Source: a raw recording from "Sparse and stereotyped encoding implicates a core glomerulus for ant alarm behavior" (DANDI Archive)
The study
The authors image odour-evoked calcium signals in the antennal lobe, the brain's first smell centre, of living clonal raider ants (Ooceraea biroi). They ask how alarm pheromones are represented across glomeruli and how alike this is between individuals.

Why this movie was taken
It is one of many recordings, across ants, of alarm pheromones, general odorants or paraffin oil (negative control); this ant was also given other trials. Here a worker 91-98 days into adulthood (clonal line B; ie1-DsRed, ObirOrco-QF2, 15xQUAS-GCaMP6s) receives 12% 6-methyl-5-hepten-2-one from 2.3 to 7.3 s. GCaMP6s in olfactory sensory neuron axons brightens as calcium rises. Right antennal lobe, up lateral, right anterior, though the picture may be rotated or mirrored. Left: fluorescence, dim planes brightened. Right: largest dF/F among planes against the first two volumes, black 0% or less, white +151%; falls are not shown. Both project 8 of 33 two-photon planes, 15 µm apart, 35-140 µm deep, so depth is lost and skipped planes are unseen. 40 volumes, about 1.2 s apart, 0-47.18 s; 0.385 µm per pixel. Sideways shifts were corrected per plane; depth drift and bleaching were not. Movement or drift can cause speckle, patches or bright edges at right.

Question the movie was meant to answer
Does calcium in the olfactory axons change around this odour, and if so where, when and for how long?

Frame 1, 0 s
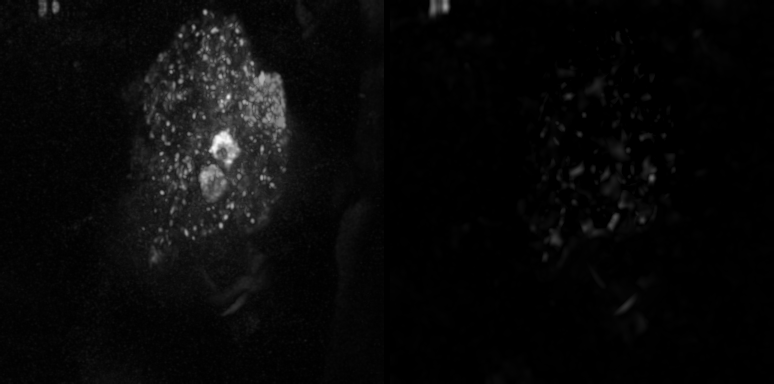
Olfactory sensory neurons in the ant's antenna send their axons into the antennal lobe, where axons that share a receptor generally converge on one glomerulus and excite projection neurons and local interneurons. Clonal raider ants have roughly 500 glomeruli, so an odour can be encoded by which of them become active. Here GCaMP6s is in the Orco-expressing sensory neurons, so the signal reports calcium in their incoming axons, not the output of the lobe. When an odorant opens the Or/Orco channels, the neurons fire, and calcium enters the terminals and drives transmitter release. The experiment asks which terminals 6-methyl-5-hepten-2-one, a ketone used as an alarm signal by some other ants, will recruit.

The lobe is now at rest, more than 2 s before the odour. Two compact, bright structures near its middle are probably glomeruli; one has a dim core, perhaps because axon terminals concentrate at its rim. Their resting brightness may reflect more indicator, denser terminals or higher resting calcium. The many puncta could be axonal varicosities or indicator or autofluorescent granules. dF/F shows only weak scattered flecks, with no glomerulus standing out, and this volume helps define the baseline, so these flecks probably reflect noise and slight movement.

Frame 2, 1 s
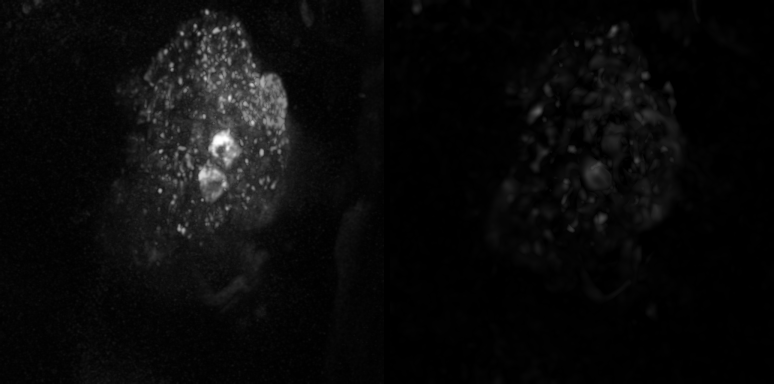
The sensory axons are still without the test odour, and the lobe shows no convincing calcium event. Instead, the brain has probably shifted slightly in depth: many puncta in one half of the lobe have faded or vanished, the rounded lobule at the lobe's edge has a cleaner outline, and the lower of the two bright glomeruli now shows a notch. Calcium entry would brighten terminals in place rather than change which structures are visible. Ants' brains can move with muscle contraction or haemolymph pumping, though the cause cannot be seen here.

A faint rounded dF/F patch overlaps that lower glomerulus. Spontaneous firing in its axons could produce this, since many insect olfactory neurons fire without odour, but a different slice of the glomerulus entering the plane is at least as likely. Because this volume is half of the baseline, the patch is only a difference between two resting volumes, and it shows how large a non-odour change can be.

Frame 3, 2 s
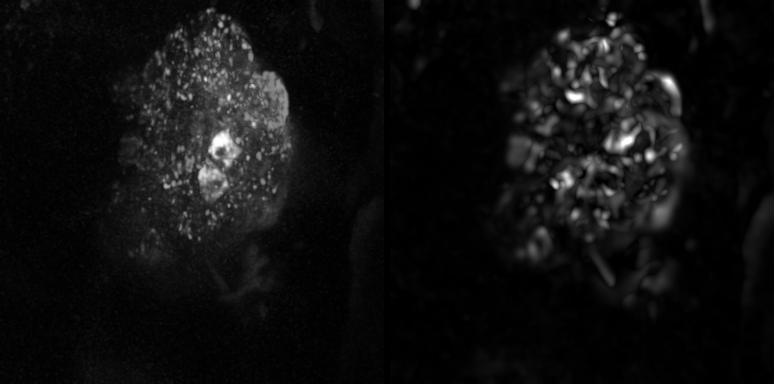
The brain has probably moved again, further than before, so this volume does not show a clear odour response. dF/F rises in crescents and flecks across the whole lobe, with a bright arc along the outer rim of the edge lobule and a patch on one flank of the upper bright glomerulus. A smooth, glomerulus-sized patch also appears at the lobe margin below the edge lobule, and a ring near the opposite lower margin. Tissue outside the lobe brightens too, and a thin, straight process appears below it, so displacement explains the set best. Odour-driven calcium should instead fill particular glomeruli, since their axons share a receptor. The two bright glomeruli keep roughly their resting brightness, while the puncta again change pattern.

The odour begins at about this volume, but vapour must still reach the antenna and calcium must build up in the terminals, so little response is expected yet. The smooth patch, and a faint, blocky patch at the lobe margin opposite the lobule, are more glomerulus-like. Either could be an early response, but tissue shifting into the plane is equally plausible; a real response should persist or grow during the odour.

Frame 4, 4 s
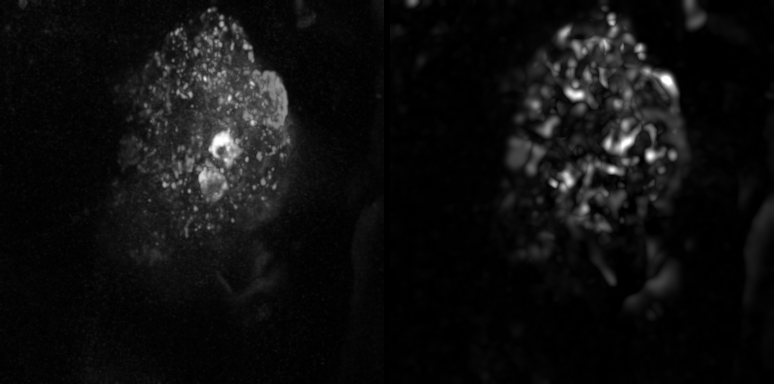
The odour has now been on for more than a second, yet the sensory axons show no clear response. The brain has mostly stayed in the displaced position it reached in the last volume. Most dF/F crescents and flecks recur in place, including the rim of the edge lobule and the flank of the upper bright glomerulus, and neither bright glomerulus fills in as a whole. The smooth patch below the lobule has almost vanished while tissue outside the lobe brightens, which fits a further shift better than axons being excited. A response should build while odour is present, so that patch fails the test.

The blocky, glomerulus-like patch opposite the lobule persists but has not clearly grown. That weakens the case for an early response, since calcium and GCaMP6s fluorescence would usually build up during the first seconds of odour. Persistence alone is not decisive, because displaced tissue persists too. Vapour may have reached the antenna late, or the responding glomeruli may lie in unshown planes. A weak response could also be hidden by the motion.

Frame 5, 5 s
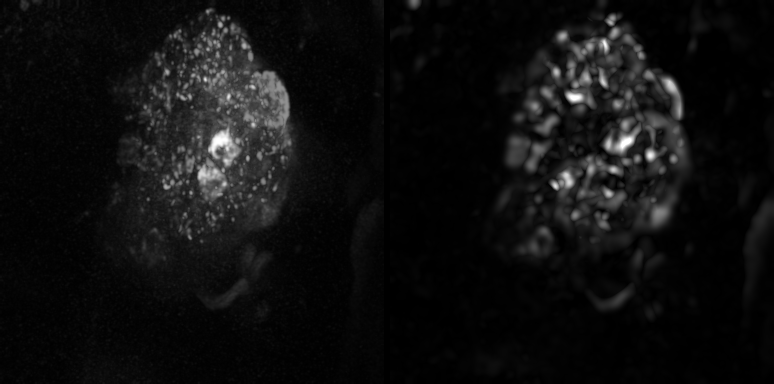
The sensory axons may be starting to respond in one small place, nearly 3 s into the odour. A compact patch between the blocky patch and the lobe's tip, on the side away from the edge lobule, rises from about 30% to 50% dF/F, and its fluorescence rises with it. It is only about 8 by 15 µm, perhaps a small glomerulus or a bundle of axons. If neurons sharing a receptor were firing, calcium would fill their terminals as such a patch. I call it the tip-side patch; it is only a candidate, because the brain has moved again.

The larger smooth patch below the edge lobule is more conspicuous, but it has merely returned: it was there at 2 s and gone by 4 s. The ring near the opposite lower margin returns with it. Outside the lobe, the straight process has gone and a curved band has replaced it, so both are probably tissue sliding into sampled planes. The blocky patch is almost unchanged, which further favours displacement there. If odour drives the tip-side patch, it should hold while the lobe moves to and fro, then decay after the odour ends at 7.3 s.

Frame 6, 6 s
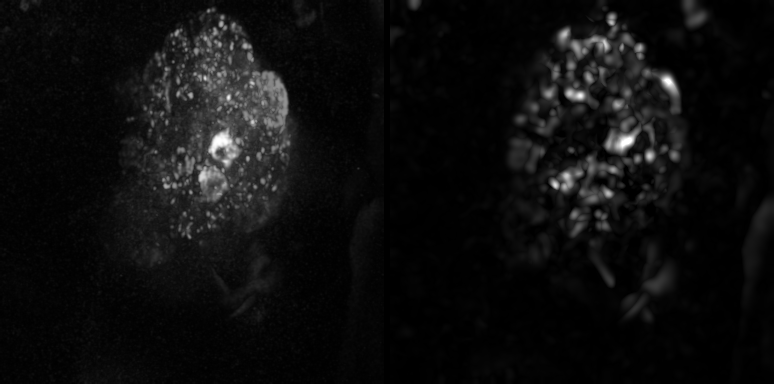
The sensory axons of the tip-side patch are probably responding to the ketone. The patch holds at about 55% dF/F while the lobe moves beneath it, and a thin strip beside it is brighter in the fluorescence too. Movement alone should not spare it, because the same shift erases the smooth patch below the edge lobule, fades the ring near the opposite lower margin and the diffuse band along the lobe's edge, and brings the straight process back outside the lobe. In this ant's two other trials with the ketone, a patch at nearly the same place brightens at about the same time, which favours calcium entering a particular set of axons. The response is weak and confined, so most sensory axons show nothing I can separate from motion.

The smooth patch has now come and gone twice during steady odour. GCaMP6s usually takes around a second or more to dim after calcium falls, so such losses within one volume are hard to explain by neural activity; that patch is most likely tissue passing through a sampled plane. The blocky patch opposite the lobule is somewhat dimmer, the reverse of calcium building up. The streak on the upper bright glomerulus's flank and the lobule's bright rim persist without filling either structure, so displacement explains them better.

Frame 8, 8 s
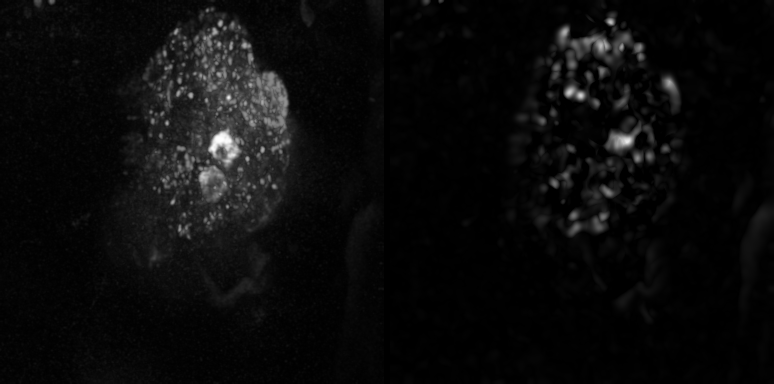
The tip-side patch stays bright to the end of the odour, as continued firing of its sensory axons would produce, and then dims sharply by 8 s. That fall cannot be read as calcium clearing alone, because the brain has probably moved back toward its baseline depth at the same time. Most of the lobe's dF/F dims together: the lobule's rim, the blocky patch opposite it and many flecks. The tissue and straight process outside the lobe fade too, and the puncta change pattern again.

The smooth patch below the lobule returned near 7 s, along with the band on the lobe's edge, then both vanished. It has now been present at 2, 5 and 7 s and absent at 4, 6 and 8 s. This alternation fits tissue passing in and out of a sampled plane, perhaps with muscle contraction or haemolymph pumping, better than calcium held up through the odour.

The patch flanking the upper bright glomerulus outlasts most others, though it is dimmer. It was present from odour onset and never filled the glomerulus, so residual displacement is likelier. The glomerulus as a whole has hardly changed in brightness since 2 s.

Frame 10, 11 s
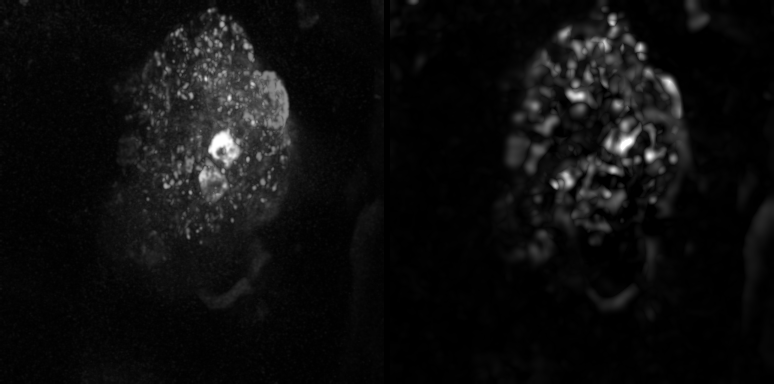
The sensory axons in the upper bright glomerulus have probably begun to gain calcium, 2 to 4 s after the odour ended. The glomerulus brightens as a whole at 10 s, when the lobe is still close to its position at 8 s, and by 11 s it is about an eighth brighter than at 8 s. Its rim thickens while the lower bright glomerulus hardly changes, so a general gain in brightness is unlikely. Lingering ketone, slow recruitment or a rebound at offset could cause this; fly sensory axons can also show a different activity pattern after an odour than during it (PMC5960692). In this ant's two other ketone trials, the glomerulus starts brightening at almost the same time. A slightly different slice, or something else timed to the recording, is not excluded.

The tip-side patch recovers only to about half its odour level as the lobe moves away from baseline again, which suggests its response is fading. The movement is slight at 10 s and larger by 11 s: a curved band appears outside the lobe, a structure beyond the upper edge brightens, and the blocky patch and the ring near the opposite lower margin return. Their return without odour shows that neither needs it.

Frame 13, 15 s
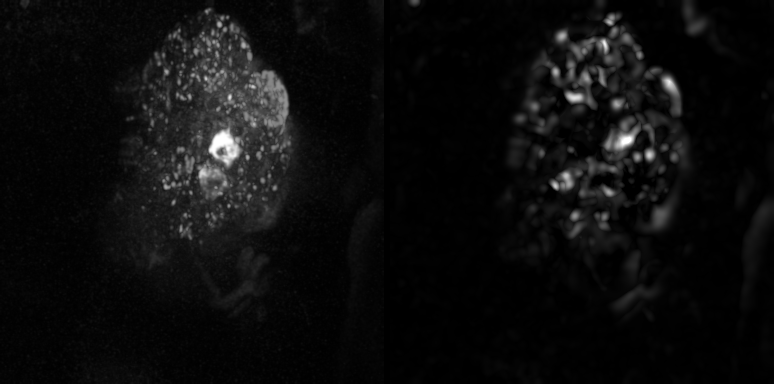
The sensory axons in the upper bright glomerulus are probably still gaining calcium, since it is now about a fifth brighter than just after the odour, while the lower one dims. The tip-side patch fades over the same seconds. By 15 s the lobe sits much as it did at 5 s, yet the patch shows only about 10% dF/F instead of about 50%. Comparing like positions, movement is a poor explanation for that loss, whereas an odour response that decays after offset fits well.

The brain has probably held its displaced position until about 12 s, then moved to another depth or tilt by 13 s. Outside the lobe, a branching set of processes replaces the curved band, while the ring near the opposite lower margin fades and the blocky patch opposite the edge lobule dims by 15 s. The smooth patch below that lobule returns at 13 s and is still there at 15 s, nearly 8 s after the odour ended. It therefore does not need ongoing odour, and its return alongside new outside tissue favours displacement.

The lower bright glomerulus now shows a dimmer core and rim, as a new slice through it would. The patch flanking the upper one remains strong, as it has at every displaced position, so it does not follow the glomerulus's own slow brightening.

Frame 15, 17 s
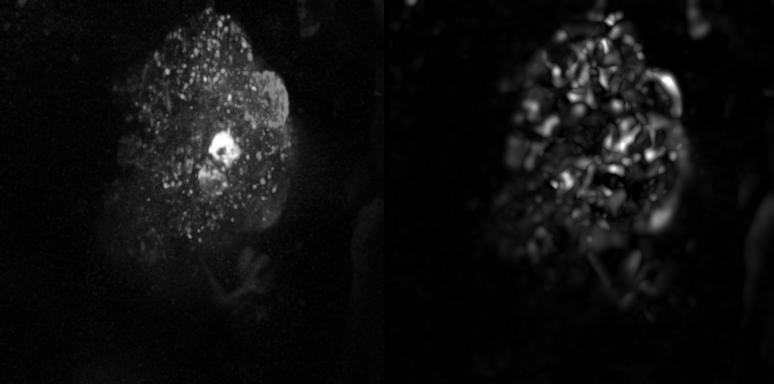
The upper bright glomerulus stays bright almost 10 s after the odour ended, so its sensory axons probably still hold raised calcium, while the brain swings in depth and partly back within about two seconds. The smooth patch below the edge lobule dims sharply at 16 s, then returns brighter at 17 s with the band along the lobe's edge. GCaMP6s in axon terminals would rarely lose and regain so much signal this fast. Outside the lobe, the branching processes likewise become a curved band, then a straight process with rounded profiles beside it.

At 5 s the smooth patch accompanied the curved band; now it accompanies the straight process, as it did at 2 and 7 s. This could mean a complex movement path, but planes are scanned in turn during each volume, so a simple pulsation could also catch them at different phases.

The tip-side patch stays weak through this swing, which fits a response that has largely ended. The blocky patch opposite the lobule strengthens again, and the patch flanking the upper bright glomerulus breaks into streaks, both without odour.

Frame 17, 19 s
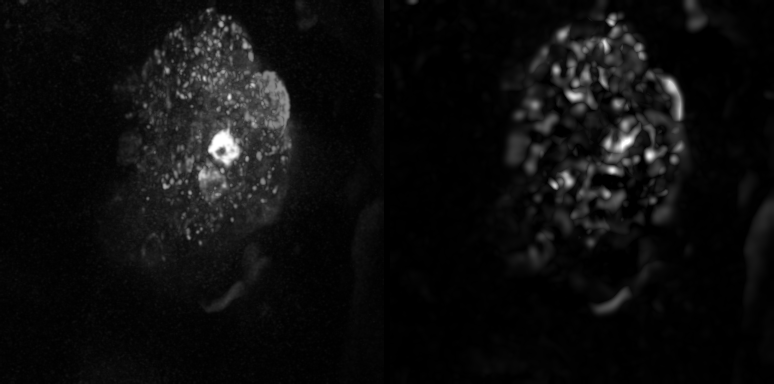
The upper bright glomerulus remains about a fifth or more brighter than just after the odour, now almost 12 s past its end, so its axons have probably not returned to rest. The rest of the lobe shows movement: the brain probably paused for about a second and then made another brief shift. Little changes by 18 s. By 19 s, the smooth patch below the edge lobule has roughly halved and the band along the lobe's edge has faded. Outside the lobe, a curved band replaces the straight process and its rounded profiles, and the ring near the opposite lower margin becomes clearer.

The patch was also dim beside a curved band at 16 s, so this looks like a return to a similar position, probably through repeated muscle contraction or haemolymph pumping. Calcium falling in the patch's axons would not swap the tissue outside.

The streaks flanking the upper bright glomerulus and the blocky patch opposite the lobule barely change. Both have been present since odour onset at displaced positions, so a slower displacement probably maintains them, even though the glomerulus beside the streaks has itself brightened.

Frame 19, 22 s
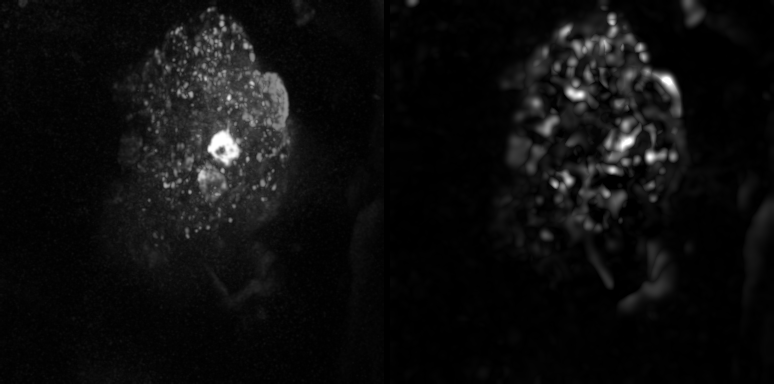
The upper bright glomerulus has probably reached a plateau, hardly changing since 19 s, so calcium in its axons may be held up almost 15 s after the odour ended. Such a long signal could reflect ketone lingering near the receptors, prolonged firing or slow calcium clearance; the frames cannot tell these apart.

The brain probably drifted slightly at 21 s and then moved further by 22 s. The smooth patch below the edge lobule fades at 21 s while the ring near the opposite lower margin and the curved band outside the lobe remain. By 22 s the patch and ring are gone, and the straight process has returned beside a thicker, bent one. I described a similar combination at 6 s, with the odour on: straight process present, patch and ring faded. Its return long after the odour suggests that the lobe revisits similar positions whether or not its axons are being stimulated.

The tip-side patch is weak here although it was bright at 6 s, as expected if only its axons had been responding. The lobule's rim brightens toward its upper end while its interior stays dim, as a shifting edge would. The streaks flanking the upper bright glomerulus and the blocky patch opposite the lobule persist with only modest changes, which fits the slower displacement.

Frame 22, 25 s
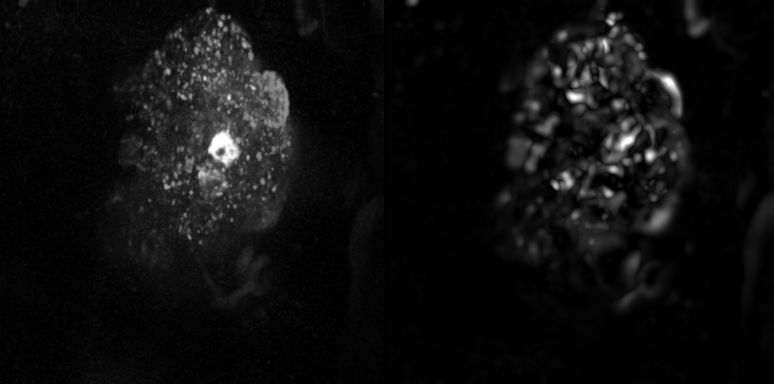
The upper bright glomerulus keeps its raised brightness almost 18 s after the odour ended, while the rest of the lobe pulses in depth. The smooth patch below the edge lobule and the band along the lobe's edge return at 23 s, fade at 24 s, then come back brighter at 25 s. Outside the lobe, the straight process gives way to a curved band and then to branching processes like those at 13 to 15 s, which also accompanied the patch. GCaMP6s in one set of axons could not rearrange that tissue. The glomerulus barely alters through these switches, which argues that its sustained brightness is not one phase of the pulsation, though a slow drift could still contribute.

Switching in successive volumes suggests that the pulsation may be as fast as, or faster than, the 1.2 s sampling. The apparent pause I noted at 18 s could therefore be two volumes catching a similar phase rather than real stillness.

At 25 s the lobe again resembles its position at 5 and 7 s, but the tip-side patch is much dimmer than then, so its response has probably ended. The streaks flanking the upper bright glomerulus and the blocky patch opposite the lobule hardly change and fit a steady displacement of their planes.

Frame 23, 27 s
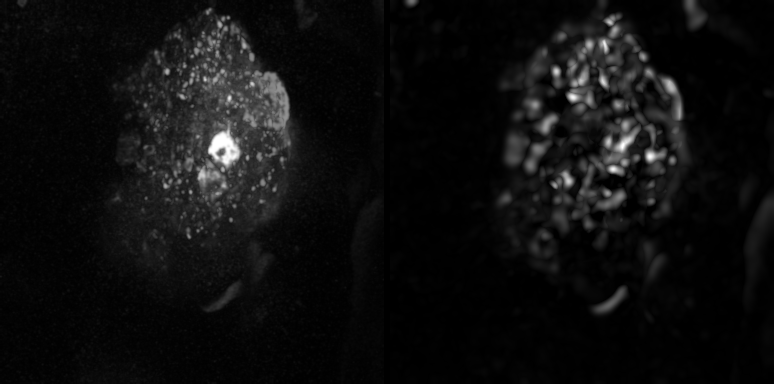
The brain has probably pulsed again, returning the lobe to a position much like that at 19 s, and the upper bright glomerulus keeps its raised brightness about 19 s after the odour ended. The smooth patch below the edge lobule fades steeply within about one volume, too quickly for calcium clearing from GCaMP6s axons to be the likely cause. The ring near the opposite lower margin reappears as it fades, and outside the lobe a single curved band replaces the branching processes. That this whole combination recurs makes a repeated movement likelier than separate firing events. The ring may be a glomerulus whose axon terminals lie mainly at its rim, but its identity is uncertain.

A curved streak strengthens just below the lower bright glomerulus without that glomerulus filling in, so it is probably a shifting edge. The streaks flanking the upper one persist, while the blocky patch opposite the lobule softens slightly; neither change tracks the odour.

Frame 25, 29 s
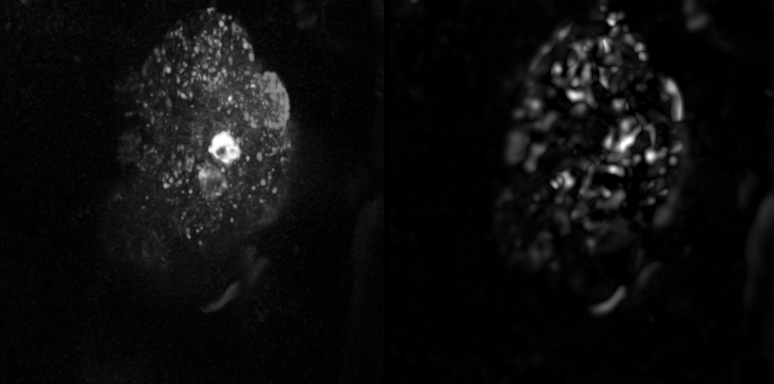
The brain probably moved only modestly at 28 s and then further by 29 s, while the upper bright glomerulus stays clearly brighter than it was during the odour, almost 22 s after the odour ended. The smooth patch below the edge lobule comes back weakly at both times, while the ring near the opposite lower margin fades, the same opposite changes seen in several earlier pulses. Outside the lobe, the curved band lengthens and dims, then largely regains its earlier shape.

By 29 s, many flecks and the haze between them have dimmed, while a thin arc appears along the lobe's upper margin, on the side away from the lobule. Falling calcium or bleaching could dim axons, but neither would add this arc or change which puncta are visible, so a partial return towards baseline depth, perhaps with tilt, is likelier. The streaks flanking the upper bright glomerulus and the lobule's rim stay strong, and the blocky patch softens only slightly, so the slower displacement has not fully reversed.

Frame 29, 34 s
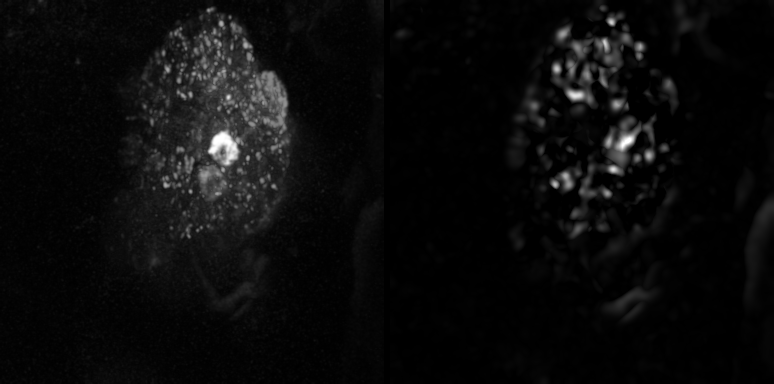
The brain probably kept pulsing modestly until 33 s, then swung sharply towards its baseline depth by 34 s, almost 27 s after the odour ended. The upper bright glomerulus holds its raised brightness through the pulses, and dips at 34 s as its dark core changes shape, so that dip is probably a new slice rather than axons falling silent. It still looks brighter than it did during the odour.

The smooth patch below the edge lobule strengthens at 30 s, weakens at 31 s and partly recovers, while the ring near the opposite lower margin is clearest at 31 to 33 s. By 34 s both have nearly gone, the lobule's rim and blocky patch have dimmed steeply, and a thin straight process beside a bent one replaces the curved band outside the lobe, much as at 22 s. Calcium leaving several sets of axons together would not rearrange that tissue.

The streaks flanking the upper bright glomerulus persist, so my grouping of them with the blocky patch under one slow displacement was too simple; different depths probably move differently. A faint dF/F patch spreads onto the glomerulus itself, which could be the new slice, its raised calcium, or both.

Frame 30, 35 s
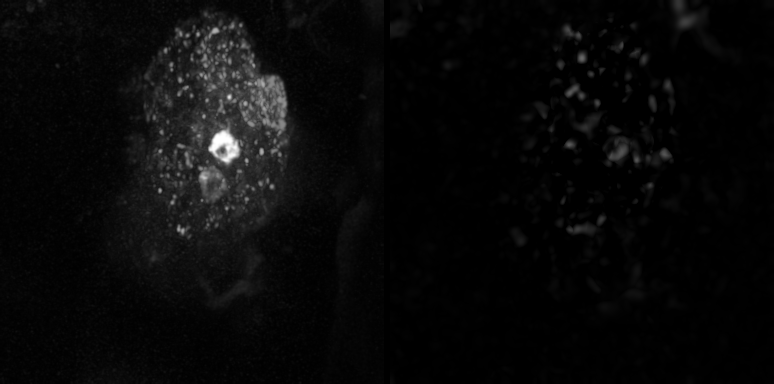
The brain has probably returned close to its baseline depth, giving the clearest view yet of what has changed in the sensory axons, about 28 s after the odour ended. dF/F collapses across almost the whole lobe within one volume. The streaks flanking the upper bright glomerulus, present in some form since odour onset, nearly vanish, so those were displacement. The lobule's outline sharpens and the lower bright glomerulus shows a notch, both as I described at 1 s. Outside the lobe, the curved band below it now gives little dF/F, so that tissue is near its baseline state too, although a structure beyond the upper edge brightens.

The upper bright glomerulus does not return with the rest. It is about a quarter brighter than at 0 to 1 s, although the lobe as a whole is slightly dimmer, and a faint dF/F patch remains on it. Raised calcium in its axons is therefore likelier than displacement, although the slice match is not exact. The lower glomerulus is dimmer than at rest, which bleaching, falling calcium or a different slice could explain. The tip-side patch has no clear signal left, so its response did not last.

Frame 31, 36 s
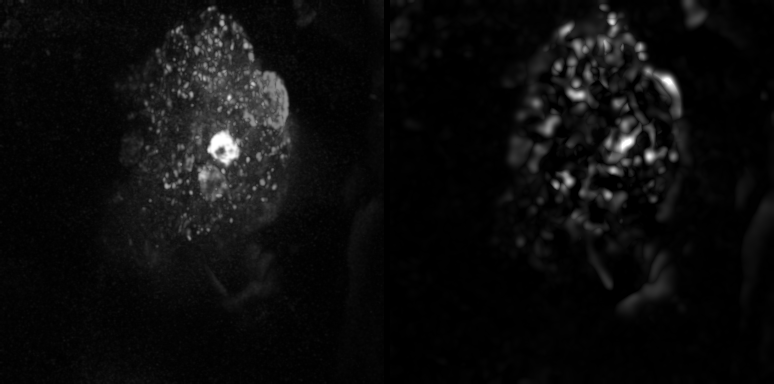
The brain has probably jumped away from its baseline depth again, and the upper bright glomerulus stays bright about 29 s after the odour ended. Within one volume, dF/F returns across the lobe as flecks and edges. The lobule's outer rim and the flank of the upper bright glomerulus brighten most, and because they switch on in one volume with the tissue outside, they are movement rather than new firing. Outside the lobe, the straight process reappears beside the bent one, and many puncta change pattern.

This combination closely resembles what I described at 4 and 22 s: a bright rim, a flank patch and a straight process, without the smooth patch or the ring. A similar jump from near baseline without odour makes it likelier that most of the change at odour onset was coincident movement rather than receptor-driven calcium, although one repeat cannot rule out an odour-triggered movement then. The tip-side patch, which was growing at 4 s in a similar position, stays weak now. The blocky patch opposite the lobule returns only partly, so the displacement differs from that of 31 to 33 s.

